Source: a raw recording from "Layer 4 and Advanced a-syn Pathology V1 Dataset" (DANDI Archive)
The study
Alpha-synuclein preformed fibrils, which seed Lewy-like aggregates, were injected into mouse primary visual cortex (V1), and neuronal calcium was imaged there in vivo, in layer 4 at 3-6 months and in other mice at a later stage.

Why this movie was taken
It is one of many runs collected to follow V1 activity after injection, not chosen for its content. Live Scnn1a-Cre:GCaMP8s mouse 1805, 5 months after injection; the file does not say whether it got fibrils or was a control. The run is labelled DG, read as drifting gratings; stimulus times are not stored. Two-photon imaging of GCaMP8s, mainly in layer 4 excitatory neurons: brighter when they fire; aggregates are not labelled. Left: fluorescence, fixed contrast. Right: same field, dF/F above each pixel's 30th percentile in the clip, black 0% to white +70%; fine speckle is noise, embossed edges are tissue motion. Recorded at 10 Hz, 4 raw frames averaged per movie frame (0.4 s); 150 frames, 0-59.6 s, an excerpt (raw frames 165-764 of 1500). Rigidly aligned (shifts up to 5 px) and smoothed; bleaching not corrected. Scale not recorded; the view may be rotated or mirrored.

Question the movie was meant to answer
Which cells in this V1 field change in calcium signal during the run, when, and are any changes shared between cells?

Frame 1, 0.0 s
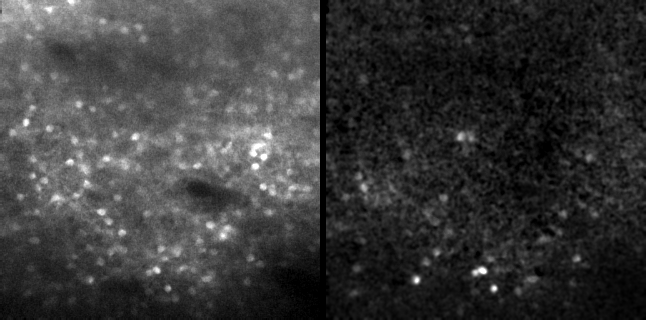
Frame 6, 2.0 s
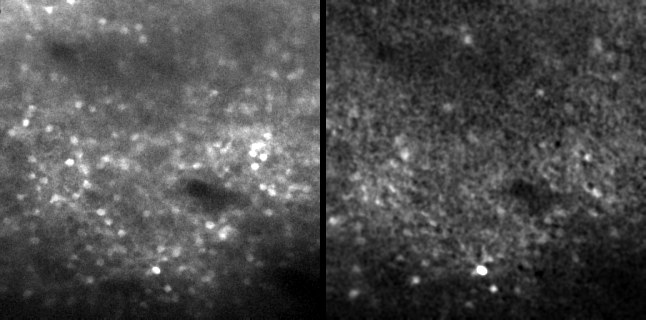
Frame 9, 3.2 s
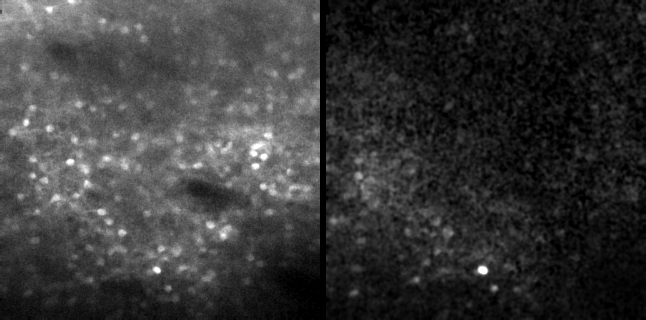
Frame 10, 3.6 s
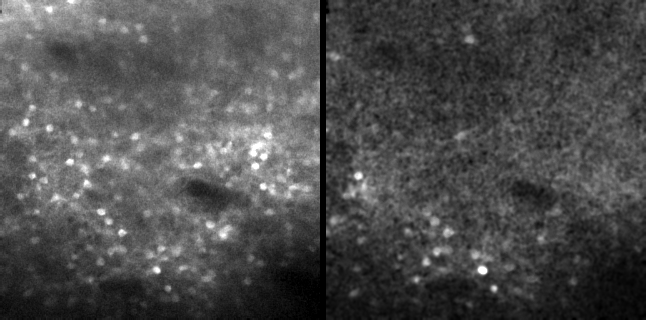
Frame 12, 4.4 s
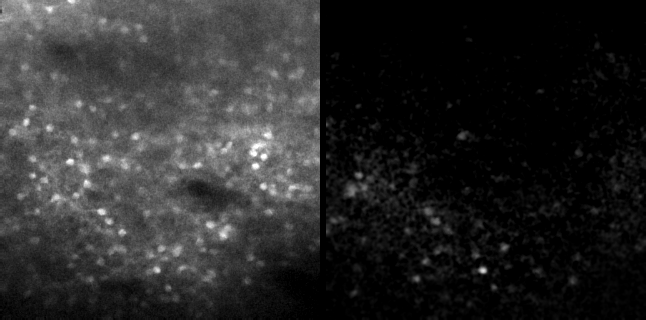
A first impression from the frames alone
A single central neuron stays on the 4 s beat, even in the deepest lulls. Besides the times already noted, a compact spot at this place is visible faintly at 8.0 s, at 35.6 s, at 40.8 s when almost the whole field is below baseline, and at 52.4 s when few cells remain. All lie within about 0.8 s of a 4 s multiple, and several cycles are skipped. That suggests input locked to a repeated event with selective or probabilistic responses, and it is hard to explain by a broad brightness change. Tuning to one grating is plausible, but so many hits would suggest broad tuning or an onset response. The identification of faint spots is by position only.

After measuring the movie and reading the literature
One neuron fires on a 4-second beat
One mouse visual-cortex neuron brightens on a 4-second beat in at least 12 of the clip's 15 cycles, probably because a visual stimulus repeats every 4 seconds, and it does so about 1.4 seconds later than the average of the 22 cells on that beat.

The deciding test, alignment to stimulus times over all 1500 frames, cannot be run: the times are not stored and only 60 s are available. What follows separates what is seen from what is inferred.

Seen. The first reader's spot is a real soma. Of its 12 transients above z 2.5, 12 lie within 0.8 s of a 4 s multiple. Signal at the beat exceeds the off-beat signal in 15 of 15 cycles, and clears noise in 12 of 15. The best period is 4.00 s; the cell is the most strongly locked of 259, with shuffle p = 0.0002. The beat survives halving the clip, dropping its two largest cycles, and removing the annulus correction. The first reader overstated two things: few cycles are skipped, and at the deepest trough, 44.8 s, the cell is at baseline. The partner is not convincingly locked.

The beat is shared: 22 of 259 cells here, and 53 of 277, 60 of 290 and 48 of 285 in three other runs, including two other mice, against 0 or 1 at control periods. Against this, run 330 has only 5 of 264 and run 055 has 0 of 301.

Inferred. Different mice would not be expected to share an internal rhythm of exactly 4.0 s, and the runs are labelled as drifting gratings, so a trial repeating every 4 s is the likely cause (93%). Frame averaging passes only about a tenth of any faster rhythm that could alias to this period, and excerpting cannot create it.

The cell is late: 1.27 to 1.55 s after the locked-cell mean (95% interval), rising as core cells decline. An offset response is a slight favourite over a late response to the grating. Only 7 of 188 locked cells are clearly late and 4 clearly early, so a separate class is not shown. Amplitudes seem to repeat every eight cycles (r = 0.90, p = 0.011), as eight directions in fixed order would give; but this was noticed afterwards, weakens to 0.49-0.84 without the first cycle, and fails in the locked population.

Nothing points to synuclein; the injection group is unknown. No paper for the dataset was found. The nearest opened result is that around 90% of layer 4 cells in mouse V1 respond to gratings (PMC7092962); abundant OFF cells (PMC9072422) make a late cell unsurprising. The practical gain is modest: the likely missing stimulus clock, 4.0 s, can be read from the fluorescence.

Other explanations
Monitor light leak or field-wide brightness (about 3%): for, global brightness beats at 4.0 s, even in 055 with 0 of 301 cells locked; its source, neuropil or leak, is not settled. Against, cell A is compact, larger, and 1.4 to 1.6 s off the global and annulus phase.

Motion or focus (about 2%): in-plane shift power at 4 s is 0.5 and 2.4 and uncorrelated with A. Axial motion was not measured.

Annulus-subtraction artefact (<1%): the unsubtracted trace locks too (power 18 to 22).

Frame averaging or excerpting (about 1%): four-frame averaging could alias 2.25 or 2.75 Hz to 0.25 Hz, but the averaging passes only 9 to 11% of such a signal, and one cell's large transients lasting more than a second do not fit. The 60 s excerpt limits the test to 15 cycles and could have caught a favourable stretch; it cannot create the period.

Endogenous 0.25 Hz rhythm or pathology (about 2%): the same 4.0 s period in different mice speaks against it; not excluded by stimulus alignment.

Late ON response or drift-phase preference in place of an offset response: about 45% of the stimulus-locked case; inseparable here.

Chance from picking faint spots (<1%): rank 1 of 259, p = 0.0002.

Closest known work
Nearest: PMC7092962 (opened, passages). Two-photon imaging of mouse V1; around 90% of layer 4 cells respond to drifting gratings. Same: stimulus class, area, layer. Differs: 6.5 s gratings after 13 s blanks, about 0.8 Hz imaging, no fibrils; no late cell in the passages read. Left as new: only one cell's late phase on a 4 s beat, in a mouse of unknown injection group.

PMC6971207 (opened, passages): Scnn1a-Cre layer 4 cells with GCaMP6f, eight pseudo-random directions, 3 s on and 5 s grey. Same cell class; differs in trial length, one-photon endoscope and plasticity aim.

PMC9072422 (opened, passages): 55% OFF and 27% ON cells in mouse V1 to bright and dark patches; makes an OFF-type response unremarkable, but does not test grating offset in what I read.

PMC4537103 (opened, passages): delayed reactivation after brief flashes; evident late LFP activity was not seen with flashes over 200 ms.

PMC8643497 (opened): cortical dysfunction after striatal synuclein seeding; my grating and V1 words matched nothing. PMC7574469 (opened): not closely relevant.

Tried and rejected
A fixed 8-direction order across the population: frame-wise similarity rises at 28-32 s in several movies, but trial vectors and locked cells show no lag-8 rise. Lag 8 in ten other selected cells ranged from -0.24 to 0.82. Light leak, in-plane motion and annulus subtraction as causes of A's beat: not supported. Following the cell into 325 or 330: fields do not register. Partner as co-locked: not supported. A third apparent late cell (260, 128) and one at (175, 33) fail the bootstrap limit of 0.8 s.

